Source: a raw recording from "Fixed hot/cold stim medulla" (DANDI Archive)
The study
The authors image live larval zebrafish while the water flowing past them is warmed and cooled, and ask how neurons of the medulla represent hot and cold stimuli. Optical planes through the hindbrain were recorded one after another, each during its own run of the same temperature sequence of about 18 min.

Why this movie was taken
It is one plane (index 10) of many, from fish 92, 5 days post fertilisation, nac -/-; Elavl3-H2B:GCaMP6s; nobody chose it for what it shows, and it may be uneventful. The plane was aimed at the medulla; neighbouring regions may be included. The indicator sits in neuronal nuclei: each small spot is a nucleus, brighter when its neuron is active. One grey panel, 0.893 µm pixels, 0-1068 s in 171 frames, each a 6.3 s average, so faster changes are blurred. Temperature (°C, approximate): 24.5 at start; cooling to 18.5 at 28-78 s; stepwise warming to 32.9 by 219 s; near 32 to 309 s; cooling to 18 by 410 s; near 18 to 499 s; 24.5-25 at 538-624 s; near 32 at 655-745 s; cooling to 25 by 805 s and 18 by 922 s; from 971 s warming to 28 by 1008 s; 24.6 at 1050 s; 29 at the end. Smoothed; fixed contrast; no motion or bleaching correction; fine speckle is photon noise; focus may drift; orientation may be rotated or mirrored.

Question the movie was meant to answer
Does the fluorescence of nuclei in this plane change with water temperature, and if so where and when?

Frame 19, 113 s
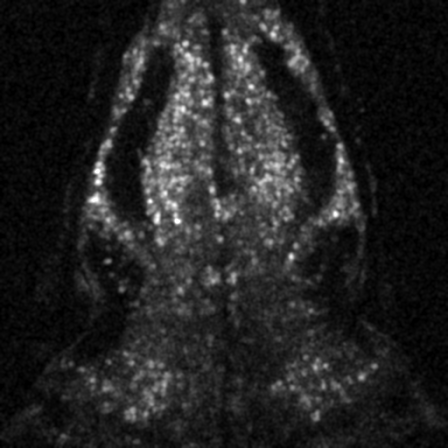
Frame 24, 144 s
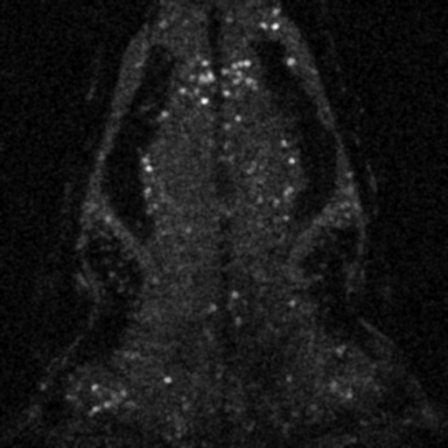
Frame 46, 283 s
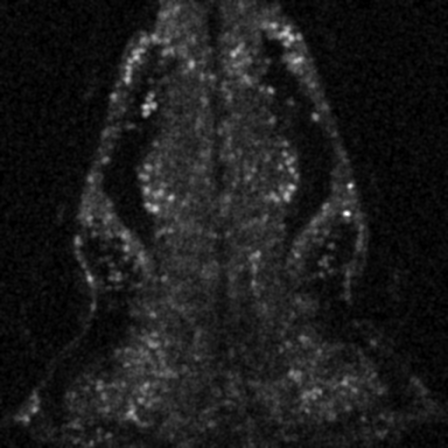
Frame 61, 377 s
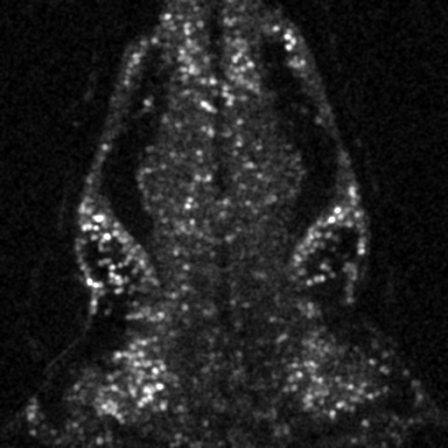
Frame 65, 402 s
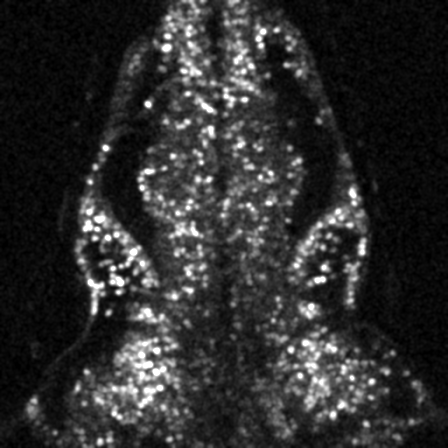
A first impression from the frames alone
Four brief medulla-wide bursts share one layout and all occur with the water near 24.5-26 °C. Seen: at 113, 364, 628 and 999 s neurons in both halves of the bulge and both outer bands brighten together, and most of the signal is gone within one or two averages. The temperature context differs: nearly steady after rewarming, cooling, start of warming, and warming. The layout differs from the cold surge, because the bulge gains most and the pockets least at 113 and 999 s. Landmarks hold at 628 s, so depth is not a sufficient cause. Inference: a motor or arousal discharge, possibly linked to crossing the accustomed temperature. The notes mention another larva with bursts near similar times, which argues for a stimulus-locked trigger. Four events cannot exclude chance.

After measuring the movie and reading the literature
Repeating two-sided hindbrain burst, not tied to 25 °C
In a young zebrafish, largely the same set of hindbrain spots on both sides flashed together four times for about six seconds; it is not the set that responds to cold, and a second fish's similar flashes came at 25 to 33 °C, mostly during or just after warming, so a link to 25 °C does not hold.

The cause of these bursts could not be tested: there is no tail record or valve log, and the source paper was not found.

What is seen is firm. Most activity in this plane follows cold, but at 113, 364, 628 and 998 s, 5-17% of 743 spots rise and fall within about one average. All 4 of 4 listed events are present. The bulge and outer bands gain most; the pockets, strongest at 75 s in the cold, change little. 28 spots respond in all four events where neighbour shuffling predicts 2.2, and 58 in at least three where it predicts 21; overlap in two or more is not above chance. A template from the other events scores 0.52-0.79 at each event and at most 0.21 elsewhere, neighbours excepted. Correlation with five cold-surge frames is near zero, although the surge itself is not one fixed pattern.

Could the recording have produced this? Averaging over 6.3 s hides onset and duration and can smear movement. No depth correction was made. At 628 and 998 s reference spots lose more contrast than in 95% of other frames, and 113 s is borderline; frames 19 and 160 are the most elongated. Movement therefore contributes. A depth jump alone is less likely, because no reference spot loses half its contrast at 113 or 364 s and the added signal does not resemble plane 10 or 12.

The 25 °C link fails: the events span 23.6-27.2 °C, and in fish 85 only 1 of 6 comparable events is near 25 °C. In fish 92 tissue position follows temperature (r=0.88), so similar temperatures show similar nuclei and an ensemble defined near 25 °C is easiest to recognise there.

Warming fits better. Of 10 events in two fish, 9 fall in warming or within about 13 s of it (3.2 expected, p=0.001). This was tested after viewing, one event is in cooling, a wider set of 38 transients is not significant (p=0.15), and two other planes of this fish show none.

By inference, a movement attempt or arousal discharge is likeliest. Published heat imaging places behaviour-driven neurons in the hindbrain (PMC10310322), and swim-locked populations there are known (PMC6134141). What remains is a description in one plane with a likely counterpart in one other fish. Tail recordings with depth correction, scored blind against warming ramps, would decide it.

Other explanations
1. Warming as trigger of the timing (compatible with movement), about 35%. For: of 10 template events in two movies, 7 fall in warming (2.3 expected, p=0.014) and 9 in or within about 13 s of it (3.2 expected, p=0.001; 8 of 9 without the last frame). Against: the 13 s window and the fish 85 events were chosen after viewing; one event (364 s) is in cooling; only 3 of 7 warming ramps here, and none in planes 12 and 15, are followed by this ensemble; a wider pooled set of 38 transients gives p=0.15. Two movies cannot support a general rule.
2. Crossing the accustomed 25 °C, about 5%. Template events in 23.75-26.5 °C: 5 of 10, 3.6 expected, p=0.24; pooled 39% vs 35%, p=0.32. In fish 92 y-position follows temperature (r=0.88), and images at 25 °C match 32 °C less (0.38-0.63) than 32 with 32 °C (0.90) or the first two 25 °C plateaus (0.82); 25 vs a later 25 °C plateau is 0.59-0.69. Ensemble recognition is thus biased towards similar temperature.
3. Depth jump exposing other nuclei, about 12%. For: reduced reference contrast at 628 and 998 s, borderline at 113 s. Against: 0 of 30 reference spots lose half their contrast at 113 or 364 s; dF does not match plane 10 or 12 structure (|r| up to 0.09), though other depths were not compared. Added activity nearby also lowers local contrast.
4. Pump or valve switching, about 5%: planes 12 and 15 lack the events under the same sequence. No valve log.
5. Photon noise or laser flicker, <1%: region-selective, bilateral, pockets stay dim.

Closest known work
Nearest: PMC10310322 (passages opened): H2B:GCaMP6s larvae, two-photon, random heat, tail recorded. Behaviour-driven neurons enriched in hindbrain, swim-start neurons in medial hindbrain, cold-excited cells in hindbrain and midbrain. Left as new: only this burst layout and its separation from the cold surge under slow water flow; no new mechanism is shown.
PMC6134141 (passages opened): a hindbrain cluster spanning several rhombomeres tightly locked to swimming; visual stimulus, GCaMP5G.
PMC12151342 (passages opened): temperature level and change both guide swim initiation; behaviour and models.

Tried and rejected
Coarse template on planes 12 and 15: best 0.64 and 0.57 against 0.82-0.95 here, mostly cold-surge frames, so no repeat claimed; a different depth may hide one.
The 709 s event in plane 12 lasts and is not a brief burst.
Fish 94: one group recurs at 131-138, 540-546, 609, 628 s (24.4-25.5 °C, 0.57-0.72), which favours a 25 °C link, but its seeds were all chosen near 25 °C, and a second group occurs at 30-33 °C.
Fish 85 is less clean than the main movie: seeds were picked by eye, and non-seed frames 27, 106, 105 and 107 score 0.57, 0.50, 0.47 and 0.41.
p^4 of four events in the band (0.004-0.017) is invalid because the band was chosen after seeing them.
First registration script failed, replaced in a check.

